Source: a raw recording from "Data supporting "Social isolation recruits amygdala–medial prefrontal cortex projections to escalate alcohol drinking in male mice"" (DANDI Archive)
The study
The authors image neurons of the basolateral amygdala or medial prefrontal cortex in male mice, before or during social isolation, and ask how isolation and the amygdala-prefrontal pathway affect alcohol drinking and neural responses to alcohol and social contact.

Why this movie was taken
It is one of many recordings collected for these comparisons, and was not chosen for what it shows. Freely moving male mouse Cohort16-M3-3 (postnatal day 149), before isolation, is in a cued two-bottle session in which a light signals about a minute of access to 15% alcohol and/or water. Cue and lick times could not be aligned, so no event can be placed in the clip. A head-mounted one-photon miniscope views the basolateral amygdala through a GRIN lens; GCaMP7f brightens when a neuron is active. Left: background-filtered fluorescence. Right: each pixel minus its 25th percentile in the clip, a difference in raw units, not dF/F. The clip is an excerpt from mid-session: 200 frames over 59.7 s, about 0.3 s apart, each averaging 3 raw frames. Motion and bleaching are uncorrected, so image shifts can also change the right panel. Scale not recorded; orientation may be rotated or mirrored.

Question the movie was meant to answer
Does fluorescence in the basolateral amygdala change during a drinking session before isolation, and if so where and when?

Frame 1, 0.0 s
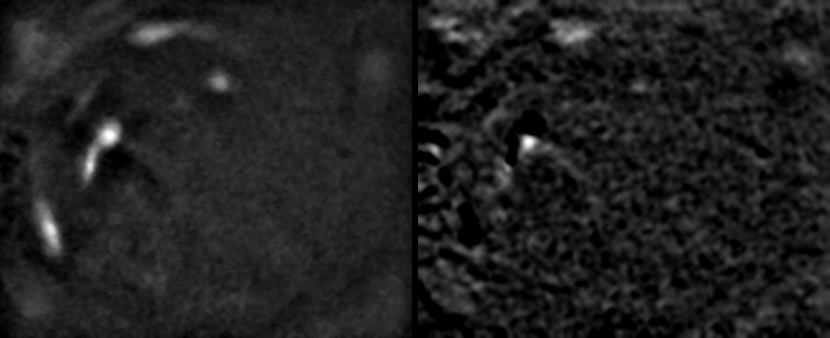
The basolateral amygdala consists mostly of glutamatergic projection neurons, restrained by local interneurons. From other work, it links cues and tastes to their value and sends that information to prefrontal cortex, striatum and central amygdala. Its principal cells usually fire sparsely. Spikes open voltage-gated calcium channels, and GCaMP7f binds the incoming calcium and brightens within a fraction of a second, then dims over roughly a second or longer as calcium is cleared, so each signal lags and smooths the firing. The recording asks whether any of these cells change activity while a still group-experienced mouse has brief cued access to alcohol or water, a baseline for later isolation.

At this moment only a few sources stand out: a compact, soma-like spot, a bright round body with a tapering tail, and two elongated profiles along the lens margin. The tailed one could be a neuron with a proximal process, or neighbouring cells blurred together; the stretched ones may owe their shape to lens aberration. Most of the field is dim, so its cells are quiet, weakly labelled or out of focus. Brightness alone does not prove firing. Beside the tailed source, the difference signal pairs gain with loss, which fits tissue displacement better than calcium entry; the upper elongated source, more uniformly above its baseline, is a better candidate for modest activity.

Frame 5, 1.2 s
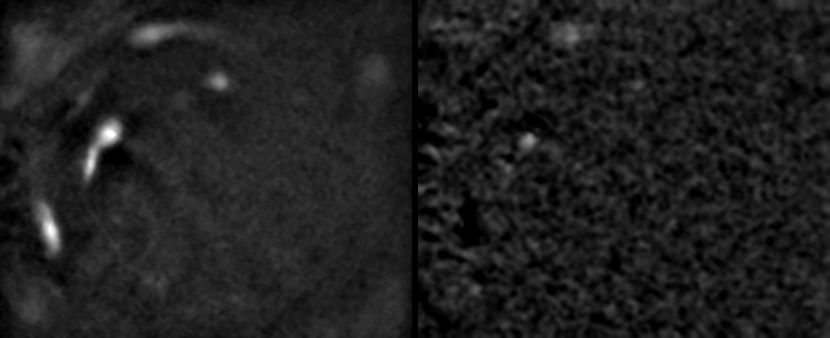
The amygdala tissue appears to be settling back toward its usual position under the lens, and no neuron shows a clear new calcium rise. Beside the tailed source, the paired gain and loss weaken slowly at first and most sharply after 0.6 s, as its offset falls to about a third of the starting value by 1.2 s. Falling calcium would dim the cell itself; a shared fade of both halves supports the displacement reading. Brain movement against the implant as the mouse moves its head is a probable cause.

The upper elongated source loses about a third of its excess over the same second. That pace would suit calcium clearance after earlier firing, and a displacement of this size should hardly change its core, so it remains a candidate for activity even though it fades alongside the motion pattern; a focus change could still contribute. A small gain remains on the tailed source's body with little loss beside it, so slight calcium elevation there is possible, though residual shift could still produce it. The rest of the field gives no sign of recruitment.

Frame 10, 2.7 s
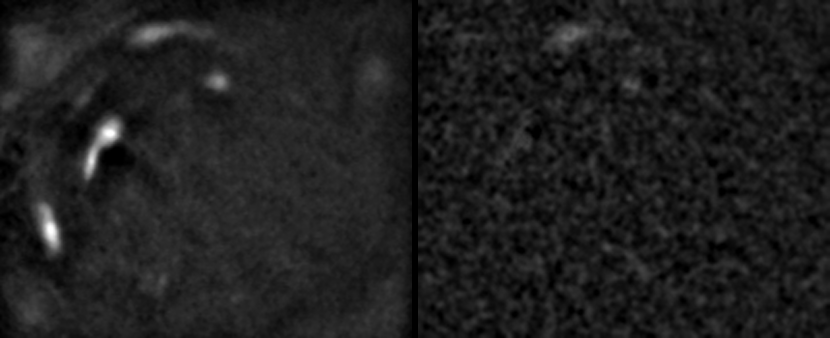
The compact, soma-like cell may have had a brief, weak calcium rise. Its excess over baseline grows from barely visible to clearest at about 1.8 s, when the tailed source's displacement signal is weak, then fades over the next 0.9 s. A few spikes followed by calcium clearance could produce that course. However, during the fade the soma shifts slightly sideways and a loss appears on one side of it by 2.7 s, so position contributes to the end of this change, and the whole change is small.

The tailed source's paired gain and loss strengthen, weaken, partly return and are almost gone by 2.7 s. This is probably tissue jitter against the lens, so the slight calcium elevation I allowed there now looks unlikely. The upper elongated source stays above baseline even when that jitter is small, which keeps it a candidate for modest, sustained activity. No broader group of amygdala cells joins in.

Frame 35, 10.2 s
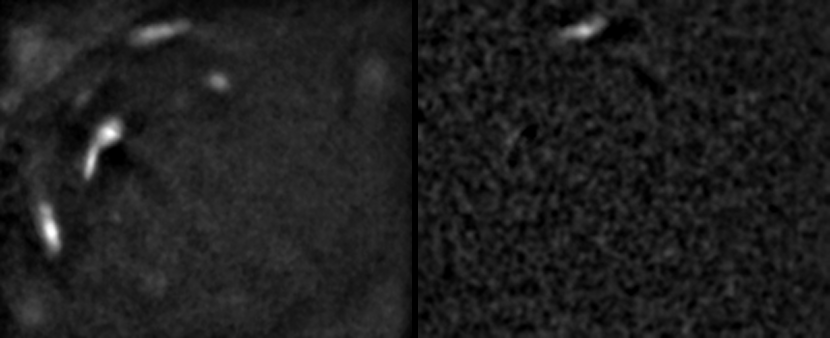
The neuron forming the bright end of the upper elongated source probably fires, the first likely calcium transient of the clip. Its signal climbs from about 3.6 s, peaks near 5.4 s at roughly nine raw units above its 3.3 s level, stays high through 7.8 s and has fallen about halfway to baseline by 10.2 s. Its core brightens without moving, the tailed and lower sources stay nearly still, and a small sideways shift would alter the core by only about a unit, so movement alone cannot produce the rise. Continued or repeated firing of one cell, followed by calcium clearance, could produce this plateau and slow fall.

The faint curved extension of the same structure dims as the bright end peaks, leaving a deficit beside the gain. Background filtering around a brightened cell would explain only part of this loss, so a slight tilt near the lens edge, or a second neighbour falling quiet, probably adds to it. The gain greatly exceeds the loss, which argues against light merely being redistributed.

The compact cell shows no sustained rise. No broader recruitment is visible.

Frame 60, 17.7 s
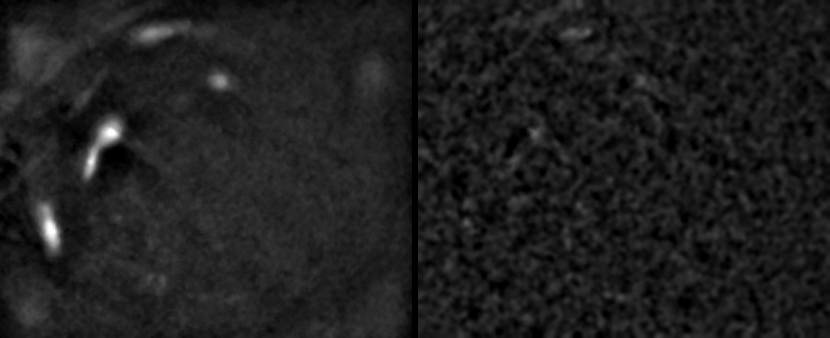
The bright-end neuron of the upper elongated source keeps clearing calcium slowly, with some tissue tilt mixed into the picture. Its core shows no abrupt drop: the excess holds near five raw units through 13.5 s, then sinks to about three by 17.7 s, the slow tail of the earlier rise. Low-rate firing could be prolonging it.

Between 11.4 and 12.9 s, the flank facing the faint curved extension dims quickly while the extension gains about six units, then fades again by 14.4 s. The tailed source's paired gain and loss reverse sides and the compact cell moves sideways over the same period, so tilt probably contributes. A brief calcium rise in a second cell is also plausible, because a simple shift of this size would change the extension far less.

Near 15.3 s, faint oblique lines appear beyond the compact cell and are gone by 16.5 s. They could be neurites or vessel edges brought briefly into view; calcium in a process is possible but unproven. By 17.7 s, no soma shows a new convincing calcium rise.

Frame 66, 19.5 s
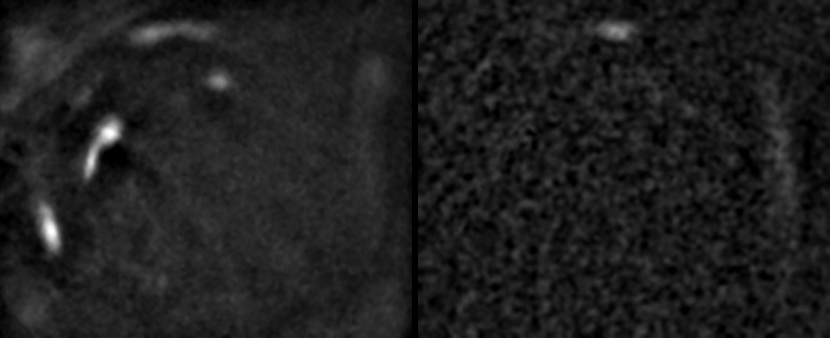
The far end of the upper elongated source begins a calcium-like rise, suggesting that its "extension" is a separate neuron or active process. After a quiet stretch at 18.3–18.6 s, this end begins to brighten at 18.9 s and strengthens through 19.5 s, while the original bright part gains nothing. Neither a clear adjacent loss nor the tailed source's paired pattern accompanies it. A short burst, with GCaMP7f accumulating signal over several hundred milliseconds, could produce this local rise. Two neighbouring cells active at different times therefore look plausible.

Along the lens margin beyond the compact cell, opposite the lower elongated source, a faint elongated band emerges at 18.6 s and is clear from 18.9 s. I will call it the first margin band. It could be an out-of-focus cell smeared by the lens edge, or calcium in neuropil. Its nearly shared onset with the far-end gain could mean co-activation, but a tilt or focus change affecting both margins remains possible. The compact cell and the dim central field show no clear recruitment.

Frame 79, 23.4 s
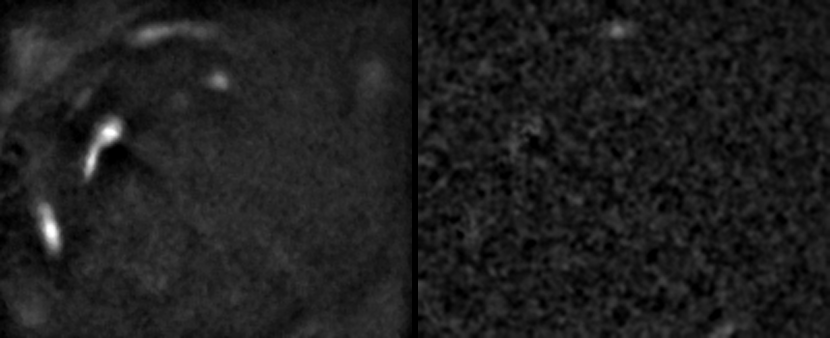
The neuron or process at the far end of the upper elongated source completes a calcium transient, the cleanest evidence of activity so far. Its excess keeps growing to a peak around 20.4 s, halves in about 1.8 s and is near a third of its peak at 23.4 s. A rise of about 1.5 s followed by a slower decline fits a short run of spikes, then calcium extrusion and unbinding from GCaMP7f. The gain stays in one place with no clear loss beside it, and the rest of the structure changes little, which supports a separate active unit.

The first margin band falls to about half by 20.1 s and leaves a faint remnant until about 22.2 s. Its onset matched this transient but its peak came earlier, so co-activation stays possible without being shown. At 23.4 s a different, narrower band switches on along the margin opposite the upper source. This second margin band could be another edge-smeared cell or process.

The tailed source gains weakly along body and tail at 21.6 s, but a gain-and-loss pattern follows, so jitter remains likelier than firing. The activity is local; no wider group joins.

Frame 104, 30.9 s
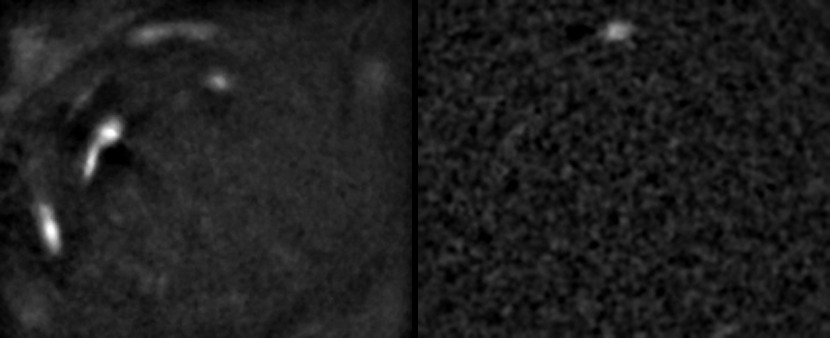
The neuron or process at the far end of the upper elongated source brightens again, probably from new firing. Its earlier transient is nearly gone by 24.6 s and undetectable by 25.8 s, as expected once calcium is cleared. It stays quiet through 30.3 s, then gains within 0.3 s and is strong at 30.9 s. The gain sits in the same place as the first transient, and the tailed source shows little displacement. The originally bright part looks slightly dimmer beside it, but that small loss had begun by about 29.7 s, before the rise, and is far too small to supply the gain. Light sliding along one structure is therefore an unlikely cause.

The second margin band brightens strongly from 26.1 to 26.7 s, then fades over about four seconds. The tailed source's paired gain and loss is strong during that rise, so tilt or shift may contribute. Yet the band was already visible from 23.4 s with little displacement, and about half of it remains at 28.8 s when the pair has weakened, so calcium in an edge cell or process is at least as plausible. No wider recruitment appears.

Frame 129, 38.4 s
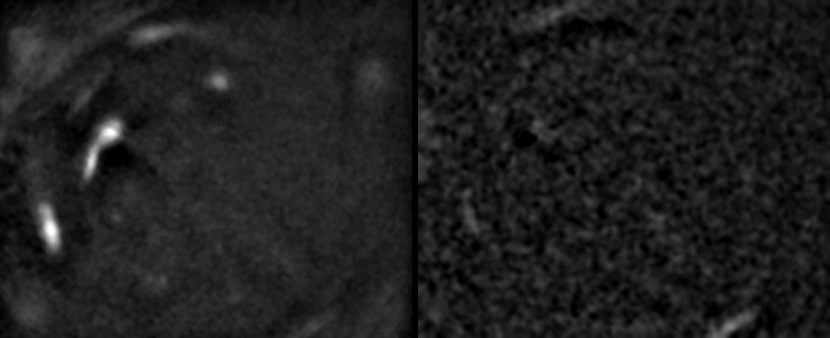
The neuron or process at the far end of the upper elongated source finishes its second clear calcium rise, and the tissue then shifts. Its excess stays strong through 32.7 s, is about halved by 33.3 s and is almost gone by 34.8 s, similar to the decline after the first transient. Calcium clearance after a short burst fits, and the fall precedes most of the displacement. The neighbouring deficit does not recover as this end dims, so light is not simply moving back along the structure.

From about 35 s, the tailed source, the upper source and the upper part of the lower elongated source all show edge gains or gain-and-loss pairs, broadly toward the upper source's margin. Simultaneous changes in separate cells favour brain movement or tilt over co-activation. The tailed body's weak gain at 31.5–32.7 s is too small to call firing.

The second margin band brightens again only by 38.4 s, within about half a second, although displacement was already strong from 35.7 s. Displacement alone therefore does not light it: calcium in a cell or process there is plausible, as is a further focus change.

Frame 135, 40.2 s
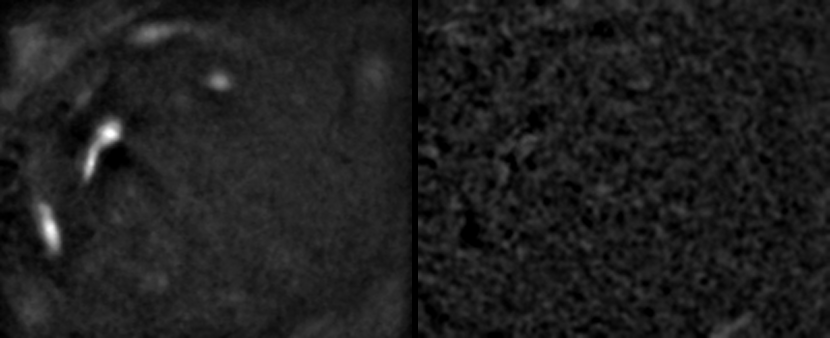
The second margin band loses signal gradually, as a cell or process would while clearing calcium, whereas the tissue shift elsewhere changes faster. The band remains strong at 38.7 s, when the gain on the lower elongated source has vanished and the tailed source's pair has weakened, then fades slowly and still keeps about half of its peak at 40.2 s. This different time course supports calcium activity there, but a slow focus change at the lens edge is still possible.

The upper elongated source keeps its outer gain and neighbouring deficit through 39.9 s, and both nearly disappear by 40.2 s. At that moment the lower elongated source shows a new loss and the tailed source's pattern changes, so renewed tissue movement explains this joint change better than two neurons changing activity. The tailed source's body gains briefly at 39.0–39.3 s, but an adjacent loss and its flicker afterward again favour jitter over firing. The compact cell and central field show no convincing recruitment.

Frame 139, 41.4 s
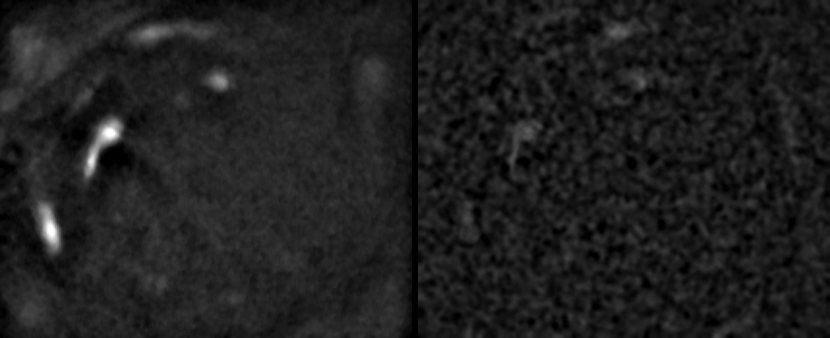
The neuron or process at the far end of the upper elongated source brightens again, but tissue movement probably contributes. This end sits slightly below baseline through 40.8 s, then switches to a local gain within 0.3 s at 41.1 s and holds it at 41.4 s. A short burst could raise GCaMP7f that fast, the gain lies where the earlier transients did, and the originally bright part shows no clear matching loss. However, the lower elongated source loses its deficit at the same moment, after the tailed source's gain-and-loss pair peaks at 40.8 s, so tissue returning toward its usual position explains part of the change.

By 41.4 s, the tailed source gains weakly along both body and tail, and the lower source gains faintly. Shared small gains in separate cells suggest sharper focus more than co-activation. The compact cell stays slightly elevated from about 40.5 s, too weakly to call firing. The second margin band fades to near its baseline by about 41 s, completing its decline.

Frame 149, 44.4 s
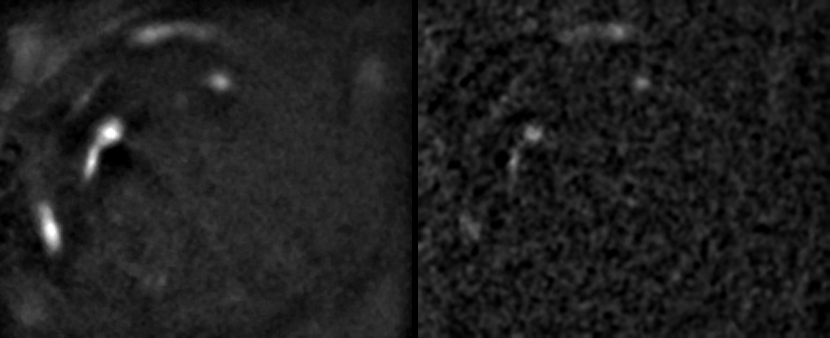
All four prominent sources gain signal together by 44.4 s, which fits tissue moving into sharper focus better than synchronous firing of amygdala cells. The tailed source gains along body and tail at 43.5 s, weakens at 43.8 s and recovers by 44.4 s, when a small loss flanks its tail. That dip and return within a second is fast for GCaMP7f in a soma. A thin oblique process nearby also looks crisper at 44.4 s, as better focus would produce, though shared synaptic drive could add some real activity.

The compact cell differs slightly: its compact gain builds from about 42.9 s and holds at 43.8 s while the tailed source dips, with no obvious loss beside it. A modest calcium rise is therefore plausible, but unproven.

The third rise at the upper source's far end nearly vanishes by 42.3 s, so any burst was brief. Its gain returns at 43.5 s and spreads along the structure by 44.4 s, alongside the others, so this return is weak evidence of firing.

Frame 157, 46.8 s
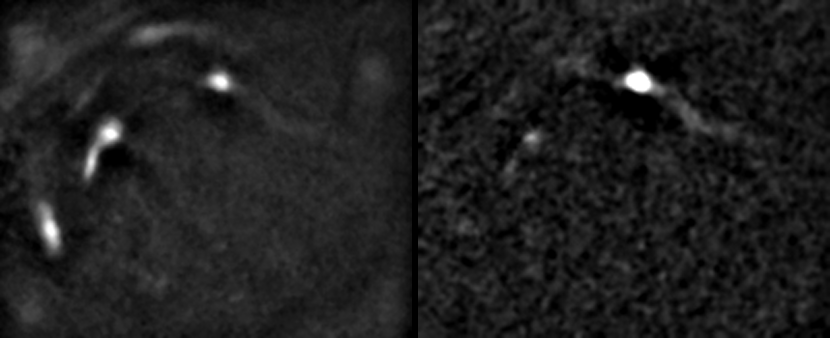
The compact cell fires, giving the largest calcium transient of the clip so far. Its small gain persists through 45.9 s, grows by 46.5 s, then jumps within 0.3 s to far above any earlier change. Spikes, probably a burst, would open calcium channels and load GCaMP7f this abruptly. The soma stays in place while the tailed and lower elongated sources show no comparable change, so movement cannot easily explain it. The dark surround lies on both sides, as background filtering around a bright cell would produce, rather than the one-sided loss of a shift.

A long process leading away from the soma brightens with it, probably a dendrite filled with calcium by back-propagating spikes, although synaptic input could contribute. Traces along a similar path at 44.7–45.6 s hint at earlier weak activity or better focus, and the oblique lines at 15.3 s may have included this neurite. The shared gain in the elongated sources has meanwhile partly faded, so this is one cell's response, not wider recruitment.

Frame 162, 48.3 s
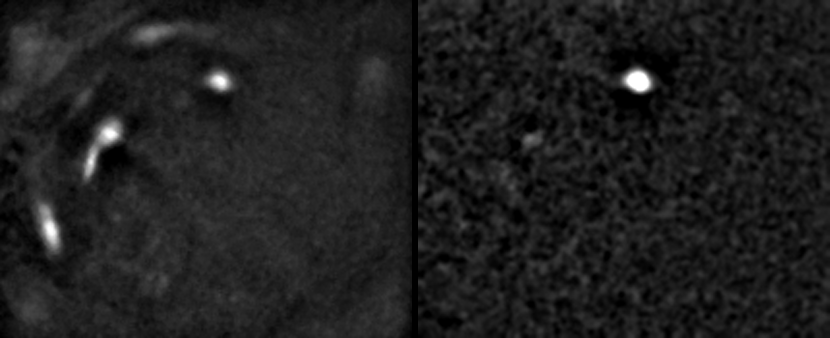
The compact cell passes the peak of its calcium transient, and its process clears before its soma. The soma's excess is largest around 47.1–47.4 s and has fallen by about a quarter at 48.3 s, while the long process retreats toward the soma through 47.7 s and is nearly lost by 48.0 s. A thin neurite has more membrane per volume, so pumps can empty it faster; its weak signal would also sink into noise sooner. In fly visual neurons GCaMP7f signals halve in about 0.3 s after brief stimuli [PMC10060165], so a soma fading this slowly probably holds its calcium for longer or keeps spiking, beyond slow unbinding of the indicator.

A fainter gain on the soma's opposite side, also fading, appeared with the burst and may be a second dendrite. The dark surround shrinks along with the soma's signal, supporting my reading of it as a filtering effect.

The tailed source still shows small gains beside a loss, strongest near 47.7 s, so jitter persists there. No other cell is recruited.

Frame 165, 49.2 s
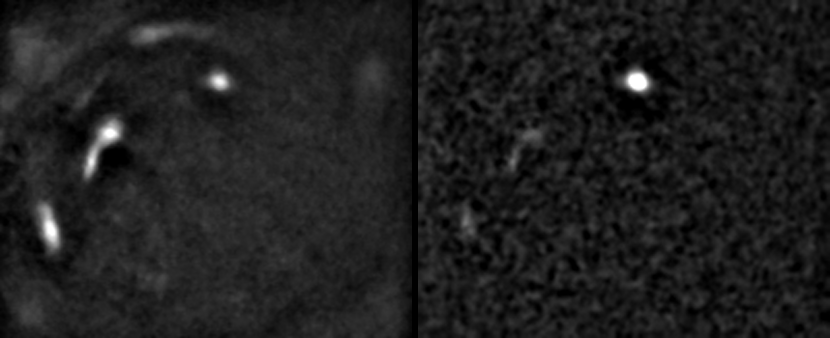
The compact cell keeps clearing its calcium load, but slowly. Its soma's excess shrinks steadily, by about a fifth from 48.3 to 49.2 s, and the dark surround weakens with it, yet about two seconds after the peak the cell is still by far the strongest signal above baseline. No second jump interrupts the fall, so the burst has probably ended or tapered. Calcium extrusion and GCaMP7f unbinding shape the tail, and low-rate spiking probably helps prolong it. The process does not brighten again.

The tailed source's body keeps a weak gain, and its tail gains gradually from 48.6 s until the two nearly join at 49.2 s. That could be a small calcium rise, but the lower elongated source flips from a narrow loss at 48.6 s to a gain by 49.2 s, so tissue shift or focus change is likelier. The upper source's far end gains faintly at 48.6 s and then fades, too weakly to call firing. The clear response remains confined to one neuron.

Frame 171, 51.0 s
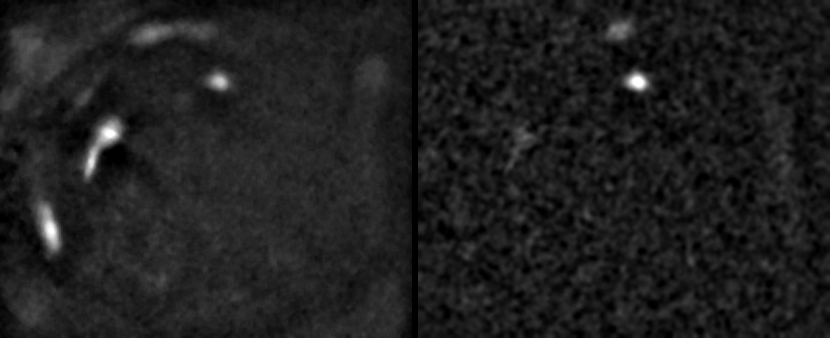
The compact cell continues to clear its calcium, now more visibly: its soma's excess shrinks step by step from 49.2 to 51.0 s, and the raw soma dims with it, without a second jump. Half of the peak is lost by about 50 s, yet nearly four seconds after the peak the cell still stands well above baseline, so sparse spiking may be slowing the return, beyond GCaMP7f unbinding alone.

As it declines, the far end of the upper elongated source begins another rise, clear by 49.8 s and strongest at 51.0 s. It builds in place without an obvious neighbouring loss, as in the first transient, so renewed firing of a separate neuron or process is plausible. The first margin band, absent since about 22 s except for faint flickers, reappears from about 50 s and weakens by 51.0 s. This repeats the near-shared onset at 18.9 s; a common tilt or common input could connect them.

The tailed and lower sources only flicker, which favours jitter over firing.

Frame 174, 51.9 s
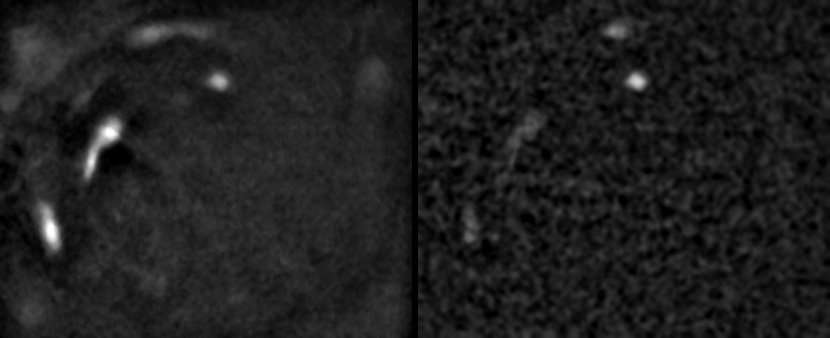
The compact cell's calcium decline becomes plainer: its soma's excess falls at each step to about a quarter of its peak by 51.9 s, dropping below display saturation, while the raw soma dims too. A steady fall nearly five seconds after the peak fits calcium extrusion without a new burst. It is slower than GCaMP7f unbinding alone would usually give, so tapering low-rate spiking remains possible.

The lower elongated source gains faintly at 51.3 s and clearly from 51.6 s, while the tailed source keeps a weak gain along body and tail whose outline changes between frames. The first margin band fades at about the same time. Tilt or focus change across the lens could produce this exchange, as probably happened near 44.4 s, although weak calcium rises remain possible.

The upper source's far end holds its gain in the same place, without spreading measurably into the originally bright part, so modest calcium activity of that separate unit remains plausible.

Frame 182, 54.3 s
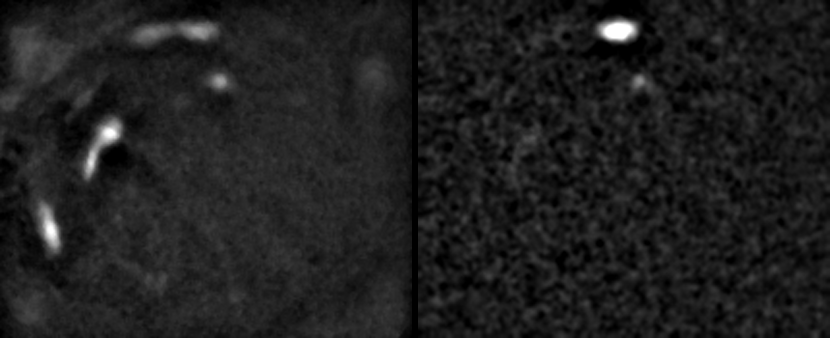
The far end of the upper elongated source fires strongly, in its largest and clearest calcium transient. Its gain stays modest to 53.1 s, starts up at 53.4 s, jumps to display saturation by 53.7 s and is near its peak at 54.3 s. In the filtered image this end becomes a distinct bright body while the originally bright part stays in place with little change, and the other sources show no matching shift. A burst loading one neuron fits far better than light moving along a structure, so this is almost certainly a separate active unit, though its smaller earlier rises remain individually less certain. The dark surround again fits filtering. Faint lines near 53.7–54.0 s, one running from this source and one beside the compact cell, could be neurites but are too brief to assign.

The compact cell continues clearing calcium and is faint by 54.3 s, about seven seconds after its peak; the neighbour's filter surround may slightly exaggerate this fall. The two neurons therefore respond in sequence, without visible wider recruitment.

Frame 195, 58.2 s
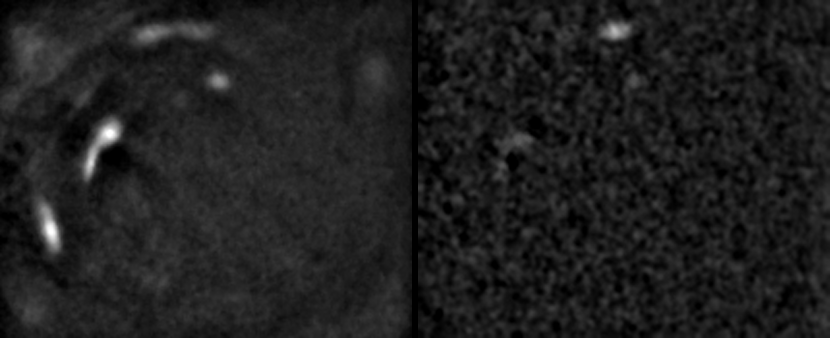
The far-end neuron of the upper elongated source passes its peak and clears calcium, completing the rise and much of the fall of a clean transient. Its signal begins to fall after 54.6 s, although display saturation hides this at first, is down by about a third at 55.5 s and by two-thirds at 58.2 s, without a second jump. In the filtered image its body dims from brighter than its neighbour to dimmer, while that neighbour stays put, which again supports two separate units. Calcium extrusion and GCaMP7f unbinding, perhaps prolonged by tapering spikes, fit this several-second fall. The dark surround fades along with the signal, as a filtering effect would.

The compact cell, little changed at 54.9 s, then drifts down to a faint trace about eleven seconds after its peak. It keeps falling as its neighbour's surround lifts, so the decline noted at 54.3 s was mostly real clearance.

The tailed source gains weakly along body and tail at 54.9–55.5 s, possibly slight calcium or sharper focus, but flanking losses by 57.6–58.2 s indicate displacement. No further cell is clearly recruited.

